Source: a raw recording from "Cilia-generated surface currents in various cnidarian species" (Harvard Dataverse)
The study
The authors applied concentrated suspensions of fluorescent beads (63-75 or 1-5 µm) to live corals, anemones, octocorals, jellyfish groups and other cnidarians and filmed them, usually three specimens or colonies per species, to trace any surface currents and ask whether cilia drive them. No treatments or controls are recorded.

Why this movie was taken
It is one of three Xenia sp. recordings with 63-75 µm beads (this is colony #2). Xenia is a soft octocoral, a fleshy colony of eight-tentacled polyps. Single magnified colour view; beads are pink, red or orange dots, and glow makes them look larger than they are. The archive lists red fluorescence lighting, but it appears to be white light. Cilia are not labelled. When beads were applied, the animal's orientation and the µm/pixel are unknown. 300 frames, 0.1001 s apart, cover 11.0-40.9 s of a 42 s video (its last part; one frame in 3 kept, shrunk 2.25x). Beads can also move by sinking, leftover flow or the animal's own movements, and can stick in mucus; whole-view shifts and focus or brightness changes can come from the camera or operator.

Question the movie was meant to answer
Do beads move along the surface of this colony, and if so where, in which direction and how steadily?

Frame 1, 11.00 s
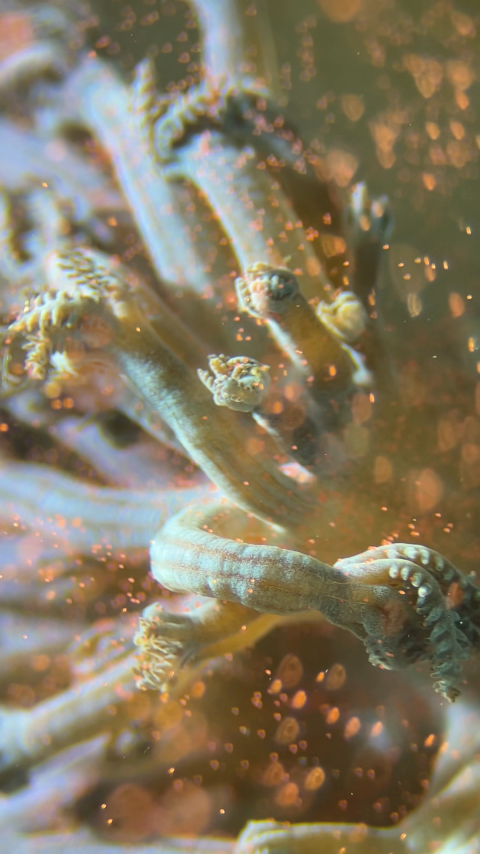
This Xenia colony is a cluster of soft, fleshy polyps, each a hollow column topped by eight tentacles fringed with side branches (pinnules) around a mouth. In Xenia generally, seawater fills the gut cavity and acts as a hydrostatic skeleton, muscles bend the column and close the crown, and symbiotic algae supply much of the food; many species also pulse their tentacles rhythmically. The lengthwise lines along the nearest column probably mark the internal mesenteries, the brown tint algae, and the pale granular sheen tiny sclerites.

The beads test whether the epidermis drives water along itself. In many corals, beating epidermal cilia move water and mucus, clearing particles or bringing them to the mouth; whether this colony does so is the question, and cilia cannot be seen here.

The polyps now look only partly open. Several crowns are bunched into tight knobs, while the nearest polyp has a bent column and tentacles curling downward with pinnules spread along them. That could be a response to handling or beads, or a phase of normal movement. Beads are suspended between polyps, and some overlie columns and tentacles, but one frame cannot separate beads stuck in mucus, carried along the surface or drifting in front of it.

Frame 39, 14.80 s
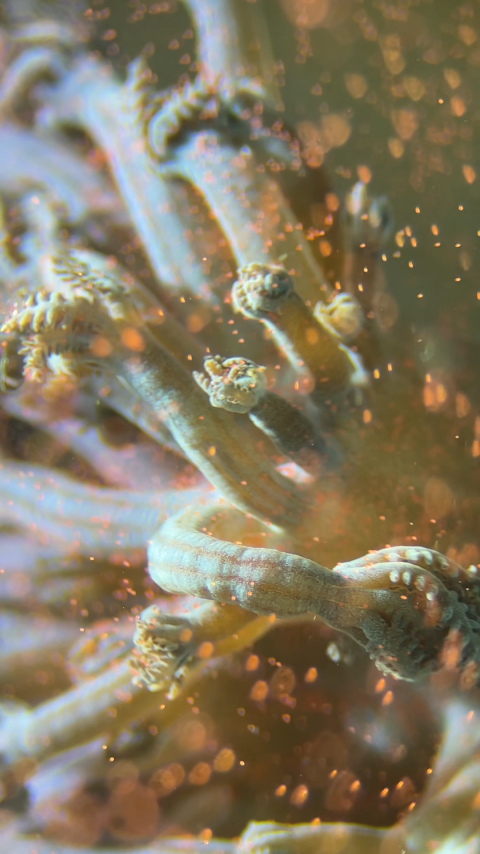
The nearest polyp is pulsing its crown. Its near tentacle is still lifting from a hanging position at 11.0 s and lies gathered beside its neighbours by about 11.6 s. At 13.1 s it sweeps down within about 0.3 s, hangs for about half a second, then lifts more gradually and is gathered again by 14.4 s. In pulsing Xenia umbellata, one measured polyp contracted its tentacles in about 0.6 s and spread them over about 1.8 s (PMC12377810), so the quick sweep is probably contraction and the gathered posture the relaxed one. A blurred tentacle behind the crown vanishes during the sweep, as if the whole crown narrows, but the mouth side is hidden. The column stays extended, so this is not withdrawal. The larger neighbour makes its own quick stroke at 11.4 s and the small polyp beneath at 12.9 s, while the knobbed crowns stay bunched.

Beside the upper columns, suspended beads at several depths move toward the colony and somewhat downward; beads below the nearest crown mostly rise, so uniform sinking cannot explain both. Leftover flow and water drawn by strokes could contribute. Many beads overlying the large upper column meanwhile keep their places, probably held in mucus or settled there. So the clear bead movement is in the surrounding water, which does not by itself implicate cilia.

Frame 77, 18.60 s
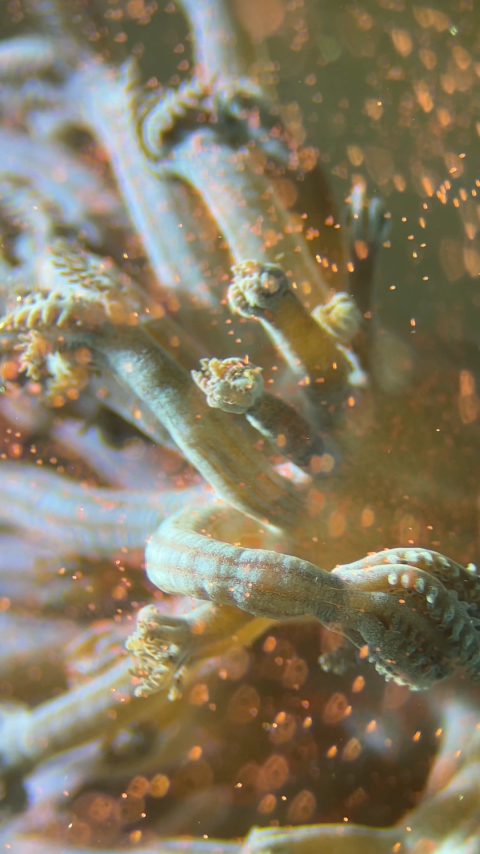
The nearest polyp repeats its stroke, which strengthens the case for rhythmic pulsing. Its tentacle sweeps down at 16.1 s, hangs until about 16.8 s, and is gathered again by about 17.5 s. That is 3.0 s after the previous sweep, probably paced by nerve-driven contraction of tentacle muscles. The larger neighbour strokes at about 17.2 s, 5.8 s after its last, so its tempo is slower. One of the knobbed crowns also moves: at 15.3 s it snaps its outer tentacles inward within about 0.3 s, then begins to loosen by 16.4 s. A knobbed shape therefore does not mean an inactive polyp.

Below the pulsing crown, sharply focused beads rise steadily and almost straight, while more blurred ones, at another depth, drift back toward the column side and downward. Neither group jumps at the stroke. Opposite drift at different depths fits leftover circulation sheared between layers, with any pulse-driven push too small or too far away to see here. Several beads on the nearest column and crown base hold position on the tissue, so surface transport is still not evident there.

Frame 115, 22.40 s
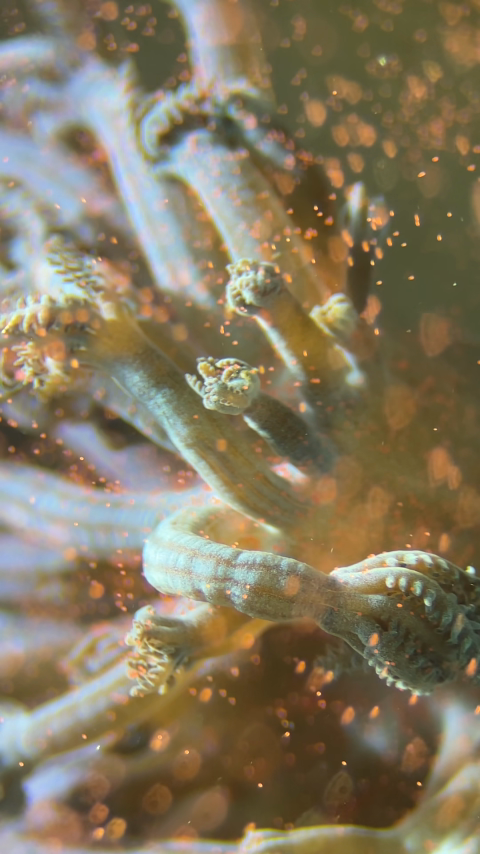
The nearest polyp completes another stroke: its near tentacle sweeps down at 19.6 s, hangs until about 20.2 s, and is gathered again by about 21.2 s. This sweep comes 3.5 s after the last, against 3.0 s before, so the pulse is rhythmic but not strictly regular. Each sweep is fast and each return slower, as expected of contraction followed by relaxation. The small polyp beneath its column pulls its tentacles into a tighter shape at 18.7 s, about 0.9 s before its larger neighbour strokes, so the two are probably paced separately.

Beside the upper columns, a loose group of beads keeps moving toward the colony and, more weakly, downward at a fairly even pace, crossing in front of a distant polyp. This looks more like a gentle background flow with some sinking than stroke-driven pushes. Over the large upper column, some beads drift the same way while others stay put. The drifters are probably in the water in front and the stationary ones held by mucus or contact, so cilia-driven surface transport remains undemonstrated.

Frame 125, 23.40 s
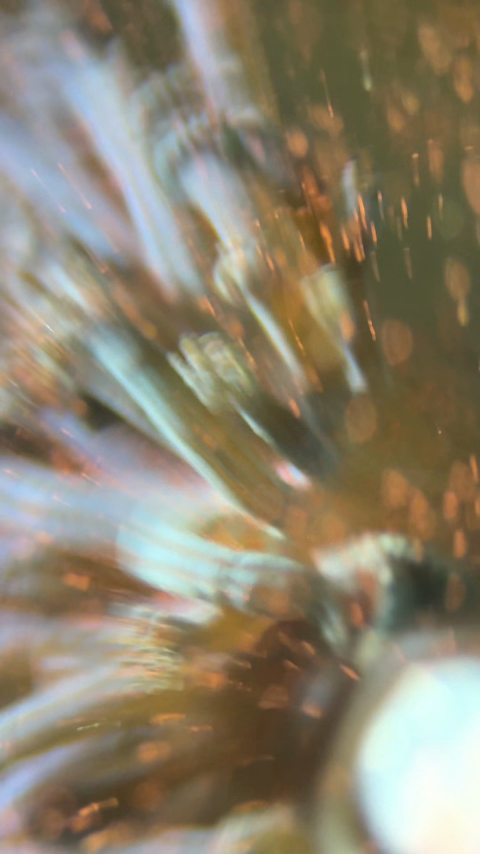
The nearest polyp makes another stroke before a disturbance reaches the colony. Its pinnule-lined tentacle sweeps down within about 0.2 s, starting near 22.6 s, then hangs nearly still to 23.3 s. This sweep comes about 3.1 s after the last, in line with the earlier 3.0 and 3.5 s, and a fast sweep followed by a hold fits muscle contraction. The larger neighbour strokes at about 23.0 s, 5.8 s after its previous one, while this tentacle is already hanging; each polyp again keeps its own time. Beads below the crown show no obvious jump during the sweep.

At 23.4 s a large, bright, out-of-focus object is beside the nearest crown, and beads, columns and crowns all smear along roughly radial lines. The object is probably an applicator. Because even distant polyps smear, light bending at a water surface dimpled by the entering tool is more likely than a water jet; in another colony of this series a similar one-frame smear appears as the tool is withdrawn. Neither a contraction response nor cilia-driven flow can be read from that moment.

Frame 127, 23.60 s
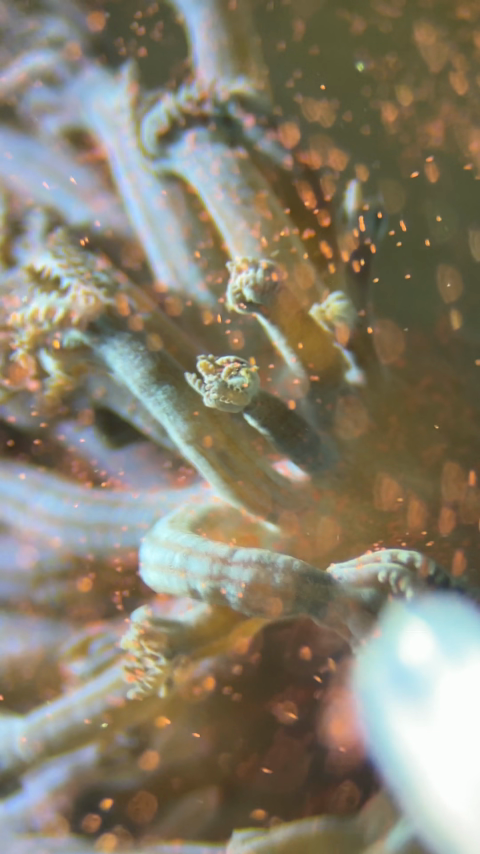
The colony shows no visible withdrawal in the 0.2 s after the disturbance. At 23.5 s the nearest polyp still has its bent column extended and its near tentacle hanging, about 0.8 s after the sweep began, so it is near the end of the contracted part of its stroke. By 23.6 s the bright object covers most of the crown and the return cannot be followed. The small knobbed crowns stay bunched, and the larger neighbour's feathery crown still holds its stroke. This interval is too short to rule out a delayed withdrawal; conduction through the nerve net and muscle shortening may take longer.

Beads and polyps recover their shapes and positions almost at once, without scattering. That favours an optical distortion over a strong water push. Blurred beads already cluster beside the object's tip, as expected of a bead applicator; contact with the tentacles cannot be established because the tool is out of focus. Beads below the crown shift little from 23.5 to 23.6 s, and several on the nearest column keep their places, so neither a strong imposed flow nor surface transport is evident here.

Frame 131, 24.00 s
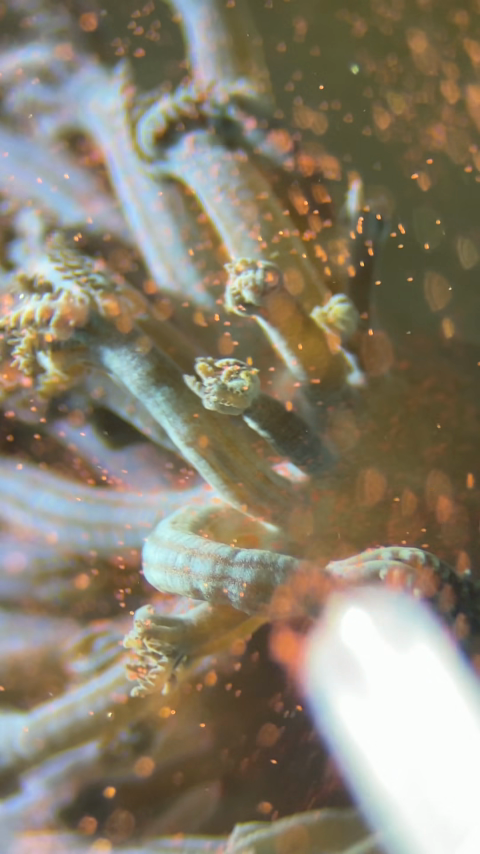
The colony is probably receiving fresh beads, and the nearest polyp has not visibly withdrawn from them. A diffuse, out-of-focus bead cloud beside the bright object's tip spreads ahead of it between 23.8 and 24.0 s, reaching across the view of the upper column and crown base. This supports an applicator releasing suspension, although beads simply carried along by the tip could look similar.

The polyp's column keeps its bend, about 0.6 s after the object appeared. Only the bases of its upper tentacles show above the tool; they stay extended, but the near tentacle is hidden, so its lift back from the stroke cannot be followed. The larger neighbour's feathery crown slowly settles outward again after its own stroke at 23.0 s, unaffected by the tool, while the small knobbed crowns do not change clearly.

Beads already below the crown barely shift, so any release has not visibly driven the water there. The expanding cloud is most simply imposed flow, not ciliary transport; later bead motion near this polyp must be read with that in mind.

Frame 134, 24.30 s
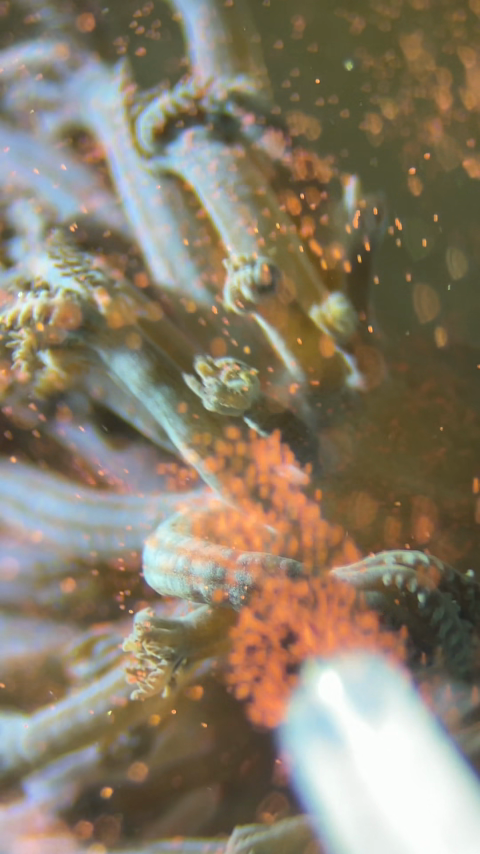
The nearest polyp has finished its stroke while receiving a fresh bead dose. As the tip backs away, the near tentacle is seen gathered beside its neighbours from about 24.1 to 24.3 s instead of hanging as it did at 23.5 s. A return within less than a second is normal for this polyp, so the tool and first beads have neither frozen the cycle nor caused a visible withdrawal; the column keeps its bend. Beads in front of the polyp need not touch it, so the lack of response may reflect weak stimulation.

A dense cloud bursts from beside the applicator tip at 24.1 s and by 24.3 s has crossed in front of the bent column toward the neighbouring polyp, thinning into separate beads. The tip retreats as the cloud advances, which confirms release and rules out beads merely carried along by the tool. The small crowns stay knobbed.

The cloud's speed and origin mark it as an imposed jet, not ciliary flow. Beads already below the crown barely move, so the push is local. Surface transport can be judged only once this momentum fades.

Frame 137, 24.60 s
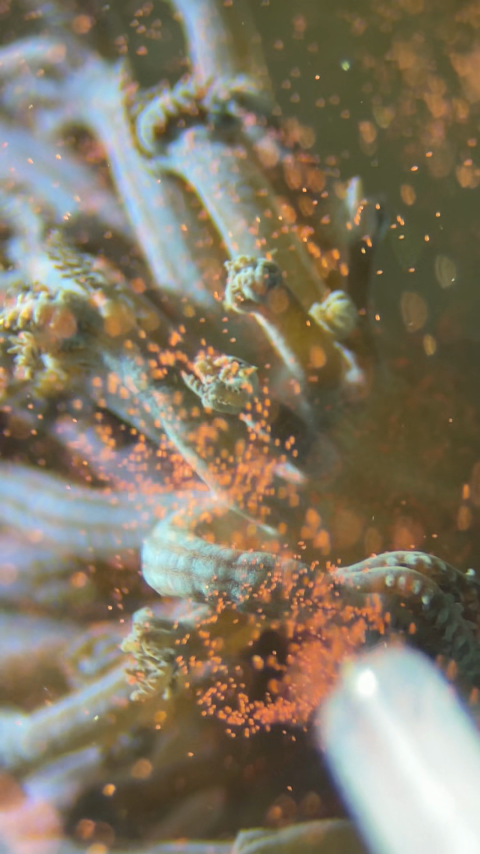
The colony is still being washed by the imposed jet, and the nearest polyp stays in the relaxed part of its cycle. Its column keeps its bend and its near tentacle remains gathered beside the others as beads pass across the crown base. It has been out of the hang for no more than about 1 s, and earlier gaps between hangs lasted 2 to 3 s, so nothing yet suggests a delayed or an extra stroke. The small crowns beyond remain bunched, with no clear withdrawal even as the front reaches one of them.

The jet is already losing momentum: beads that were streaked near the applicator look rounder by 24.6 s, while the leading cloud fans out over the neighbouring column. Nearer the tip, beads curve around a clear pocket, probably fluid rolling up as the jet spreads, and a dense haze there may be more suspension leaving. Beads beside the upper columns barely respond. None have visibly settled and then travelled along tissue, so surface transport remains untested here.

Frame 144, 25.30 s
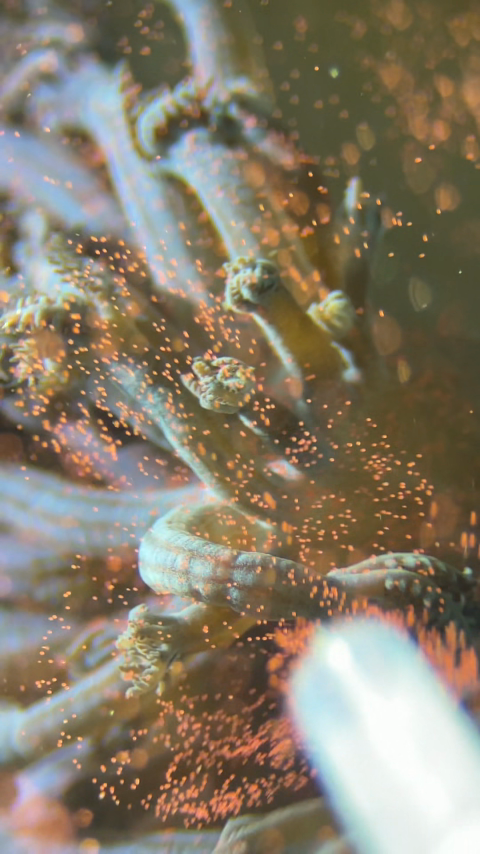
The nearest polyp keeps its crown relaxed through a second bead pulse. Its column stays bent, and its near tentacle stays gathered with pinnules in the same row, as in its usual pauses between strokes. The last hang ended soon after 23.5 s, so a wait of nearly 2 s is still within its earlier 2 to 3 s gaps: the jets have neither triggered an early contraction nor clearly postponed one. The applicator hides some tentacle tips at 25.3 s. The small knobbed crowns also show no clear response.

The haze at the tip was indeed more suspension. It bursts out as streaked beads by 24.8 s, crosses the view of the crown base, then slows and spreads beyond the polyp. Below, a dense band is pushed away from the crown, while the first cloud thins toward the feathery neighbour. Such diverging paths from one source fit jet spread and roll-up, not cilia.

Once the beads thin, few remain over the nearest column, so most probably passed in front without sticking. By 25.3 s the tip has advanced again amid streaked beads, so water is still being driven and surface transport cannot yet be judged.

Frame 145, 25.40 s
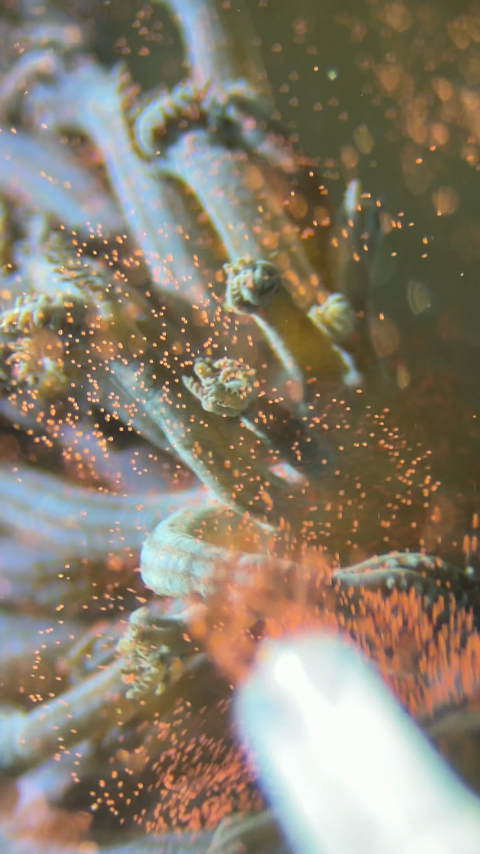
The nearest polyp is being hit by a third bead pulse, and what can be seen of it does not flinch within this 0.1 s. Its column keeps its bend and the visible tentacles stay gathered, with pinnules in nearly the same places, about 2.7 s after the last sweep began, so its next stroke is nearly due. Haze now veils the crown base, so a small contraction there could be missed, and 0.1 s is probably too short for a coordinated response anyway. The small knobbed crowns are unchanged.

The new suspension bursts ahead of the tip and spreads in front of the upper column within one frame step. Alongside it, a band of streaked beads advances toward the undersides of the arched tentacles, partly uncovered as the tip shifts sideways. Beads beyond the crown and near the distant polyps move far less. So fast, local and tip-centred motion again indicates expelled water, not cilia. This pulse restarts the imposed flow, postponing any test of surface transport here.

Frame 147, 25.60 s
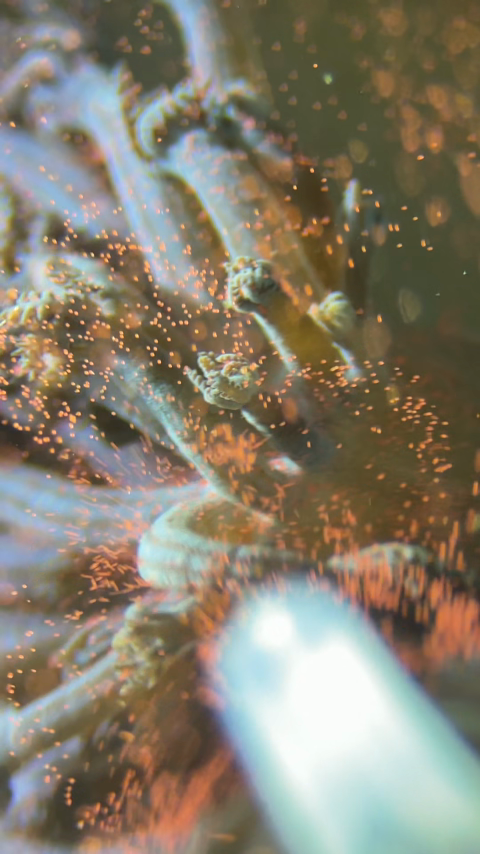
The nearest polyp keeps its column bent as the third bead pulse sweeps past. The haze over the crown base clears by 25.5 s and shows the same smooth, lined bend, so the contraction it might have hidden is not evident there. The upper tentacles still in view are in the gathered posture, but one shifts slightly and loses detail behind streaked beads. With about 2.9 s gone since the last sweep, that could be the start of the next stroke or a push from the water; the advancing applicator now covers most of the crown and hides which.

The pulse fans out beyond the bend within 0.1 s, one part toward the neighbouring column and another past the outer curve. By 25.6 s the streaks point in diverging directions. Some of the jet may be deflected by the column, though beads could also pass in front of it. Few beads remain over the bend, so little capture by mucus is evident. The small knobbed crowns stay closed, and beads farther away move much less. The flow is still imposed, leaving ciliary transport untestable here.

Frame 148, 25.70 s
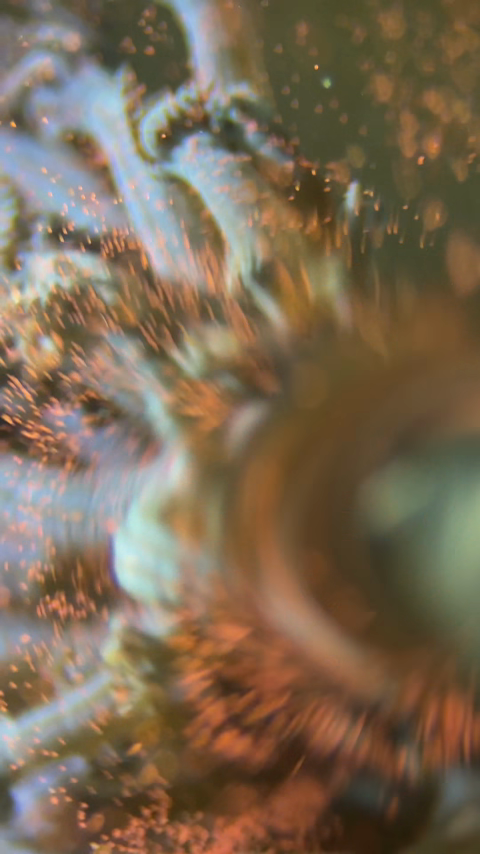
The colony cannot be judged in this frame, because the light path to it is disturbed. Within 0.1 s a large round, dark-rimmed zone has replaced the applicator tip in view, and beads, columns and crowns around it are drawn into streaks pointing outward in a fan. A dimple in the water surface, left as the tool is pulled out, would act as a lens and do this; a similar radial smear came when the tool arrived at 23.4 s, and another colony in this series shows one as the tool leaves. A trapped air bubble is a less likely alternative.

The nearest polyp's bend looks pushed aside and narrowed, and the small knobbed crowns and stalks look shifted outward too. Because bending of light alone could displace them all in the same way, this is no evidence of tissue being shoved or of muscle contraction. Real water movement from the departing tool may add to the bead streaks near the zone. The nearest crown is hidden, so its stroke, due about now, cannot be followed. Nothing here bears on cilia.

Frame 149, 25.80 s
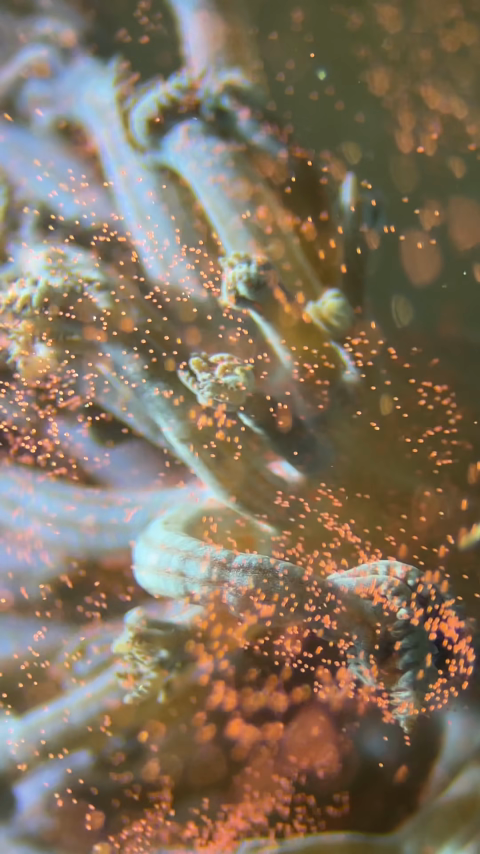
The nearest polyp has contracted on schedule during the dosing. With the applicator and the round dark zone both gone, its near tentacle hangs down again; the crown was gathered when last seen clearly at about 25.5 s, so the sweep fell between then and 25.8 s, mostly hidden by the tool. That is about 3 s after the previous sweep, matching its earlier 3.0 to 3.5 s intervals. Three bead pulses therefore neither stopped the rhythm nor made the polyp withdraw: its column shows the same lined, extended bend. The small crowns remain knobs on extended stalks.

The columns' apparent shove reversed within 0.1 s. So quick and complete a recovery fits light bending at a disturbed water surface better than soft tissue being pushed and recoiling.

Beads are now mostly compact, so the strongest flow has eased, though slight elongation near the crown suggests some persists. Many crowd the outer curve of the tentacles; whether mucus holds them or they are merely suspended there cannot be told yet. Ciliary transport remains untested.

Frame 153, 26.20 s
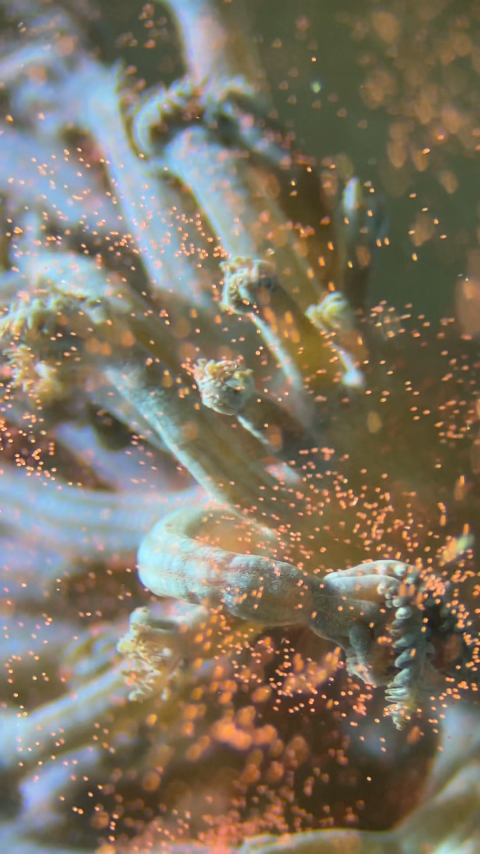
The nearest polyp holds the contracted part of its stroke as the injected beads disperse. Its near tentacle hangs almost still to about 26.2 s, roughly the half second that earlier hangs lasted, and the column keeps its bend, so the stroke is ordinary in length and no withdrawal begins. As beads clear, the narrowing where the column meets the tentacle bases comes into view; it was probably veiled before.

One small knobbed crown snaps its outer tentacles inward between 25.9 and 26.1 s, more than the slight whole-view wobble could explain. It did the same at 15.3 s without any tool present, so this may be its own slow pulse, although beads reach it at this moment and a touch response is possible.

The crowd along the outer curve of the nearest tentacles breaks up, stretching into a thinning arc around the dark space beside the hanging tentacle. Most of those beads were therefore suspended, not held by mucus. The curved path suggests jet water rolling past the crown. Few beads remain over the column, giving little sign of capture there. Beads are still leaving on leftover flow, so ciliary transport remains unresolved.

